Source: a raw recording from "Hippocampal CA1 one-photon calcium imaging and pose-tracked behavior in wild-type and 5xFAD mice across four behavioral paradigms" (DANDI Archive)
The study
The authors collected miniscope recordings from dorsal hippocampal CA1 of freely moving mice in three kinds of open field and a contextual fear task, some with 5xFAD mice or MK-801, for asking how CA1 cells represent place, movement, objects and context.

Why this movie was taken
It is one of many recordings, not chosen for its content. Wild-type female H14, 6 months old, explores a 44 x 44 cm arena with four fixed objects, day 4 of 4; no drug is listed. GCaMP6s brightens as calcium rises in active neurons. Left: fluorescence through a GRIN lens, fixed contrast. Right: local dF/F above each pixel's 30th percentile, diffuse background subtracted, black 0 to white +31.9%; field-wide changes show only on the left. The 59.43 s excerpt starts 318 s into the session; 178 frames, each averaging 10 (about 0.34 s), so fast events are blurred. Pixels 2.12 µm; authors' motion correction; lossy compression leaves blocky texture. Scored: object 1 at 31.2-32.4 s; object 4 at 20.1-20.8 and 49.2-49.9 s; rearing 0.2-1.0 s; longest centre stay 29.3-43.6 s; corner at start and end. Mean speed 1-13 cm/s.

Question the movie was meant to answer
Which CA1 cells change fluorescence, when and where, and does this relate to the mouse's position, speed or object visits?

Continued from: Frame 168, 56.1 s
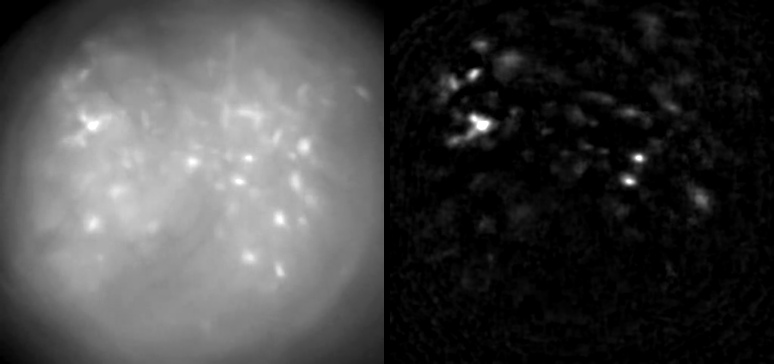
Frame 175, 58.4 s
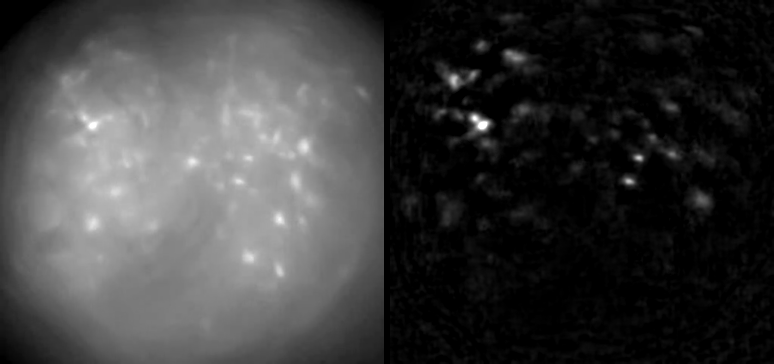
CA1 keeps one local group active while its parts wind down at different rates. The strongest source's core stays at the top of the dF/F range, so its neuron is probably still firing, but the oblique arm goes on fading, as it has since about 55 s. As the source shrinks, it resolves into two lobes. They lie where the two cells of the approach-related pair were at 49 s, and those switched on at different times, so these are probably adjacent neurons, not a soma with its process. A short row of weak spots appears on the marginal side by 57.1 s.

Nearer the margin, the compact neighbour dims as the source beside it brightens by 56.7-57.1 s, then weakens. The adjacent diffuse patch condenses into an elongated source, perhaps a neuron nearer focus outshining deeper signal.

The object 4 pair dims faster now, with a faint new source beside it by 57.8 s. Shared raw fluorescence falls, which may help unmask it. No scored contact or rear explains these changes. The mouse has been in the final corner since 55.7 s and slows from about 9 to 3-5 cm/s, so the lower speed or the corner could contribute.

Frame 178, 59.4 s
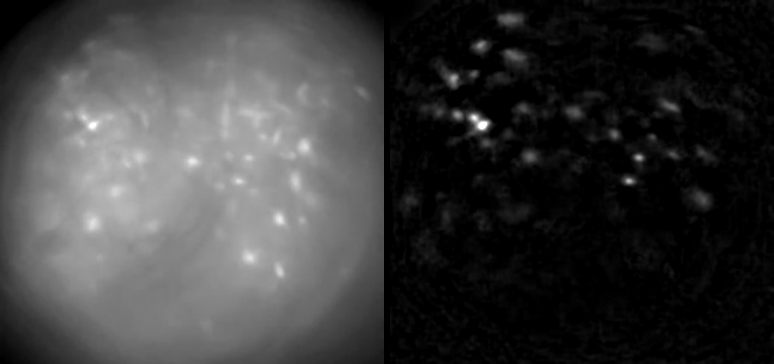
CA1 recruits several weaker, softer sources while the mouse sits in or near the corner it entered at 55.7 s, and the strongest neuron stays active. A soft mid-field source appears by 58.8 s and then levels off, fitting a short burst. A rounder one between it and the dominant cell climbs steadily to 59.4 s, suggesting continuing spikes. The rounder one also shows in raw fluorescence, so it is not merely unmasked. Their blur suggests deeper neurons. Another source switches on at the field's edge by 58.8-59.1 s.

The oblique arm keeps dimming while the dominant cell's body holds, as expected if the arm is mostly separate neurons that have stopped firing, or a dendrite that clears calcium faster. One of the weak spots beside it becomes a compact source, probably a neighbouring neuron. The object 4 pair dims only slowly.

Across the movie, two strong cells were active around both object 4 visits, which favours a place near that object or the object itself for them, and contact alone is not enough. The dominant cell stays at full strength in this corner, so it is not confined to the object. Most turnover had no matched repeat, and without the mouse's exact path, place, speed and object coding remain unseparated.

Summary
CA1 neurons fire when their inputs drive them. Calcium enters, and GCaMP6s brightens quickly and dims over a second or more. Here a small active set kept changing. Neighbouring cells took turns during 0-9 s, then a broader group joined as the mouse halted in a corner. A large soft patch lit at 15.8 s, halved by about 19 s and was nearly gone by 22 s. Compact cells brightened around the first object 4 visit, and two stayed visible to 29.9 s. A wide ensemble rose by 30.9 s, early in the centre stay, and mostly held to 34.9 s. A broad band of tissue then brightened in place (35.6-37.3 s) and faded. Another ensemble formed by 42-43 s, before the centre exit. Around the second object 4 visit the two strong cells of the first visit brightened again, one almost certainly the same neuron and one probably, and the latter dominated the final corner. Many signals outlasted a single burst's decay, so firing probably continued. Softer signals probably mix deeper cells, dendrites and neuropil.

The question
The movie answers this partly. It shows clearly which sources changed and when: compare 0.0, 19.1, 36.6, 48.0 and 59.4 s, where different sources dominate. What drove them is less clear. Contact alone is a poor explanation: members of the 30.9 s ensemble led object 1 contact and outlasted it, and the mid-field cell rose 1.3 s before the first object 4 contact but during the second. Centre occupancy is also poor, since cells turned over within the long stay. Place near object 4 is the best-supported idea, for two cells. Yet they are only two of eight signals recruited at the first visit, close to the 1-2 overlaps expected by chance. Turnover itself is not evidence for place: in another mouse of this dataset that barely moved (0-1 cm/s), active patterns changed just as fast. Whole-field brightness tended to follow speed by about 2 s (r about 0.5), but this was not consistent across mice, and the summed local activity did not rise with speed. Exact path and more repeated passes are needed.

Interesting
1. The band at 36.6 s spans several cell bodies, yet rises and fades nearly in place, its marginal end falling further than its inner end. It could be synchronous neighbours, one deep, very active cell overlapping another, or dendrites and neuropil. I am confident that it is a local calcium signal, but unsure of the source. Two-photon imaging at several depths, or source extraction across the session, could resolve it.

2. Several cells stay bright in raw fluorescence but never exceed about 8% dF/F, against 32% or more in the active cells. They may express much indicator, be unhealthy, or be quiet here; steady firing would also be absorbed into the baseline. The pattern is clear, its cause uncertain. Full-session activity, cell-type labels and histology would help.

3. The mid-field cell fires around both object 4 visits, with the same outline to about 1 µm. It also strengthened at 22.8 s, as the mouse re-entered the centre without contact; its weak signal at 36.6 s is the tail of that first episode. The identity is near certain, object selectivity is not. Compare all visits in the session with position- and speed-matched controls, then move the object.

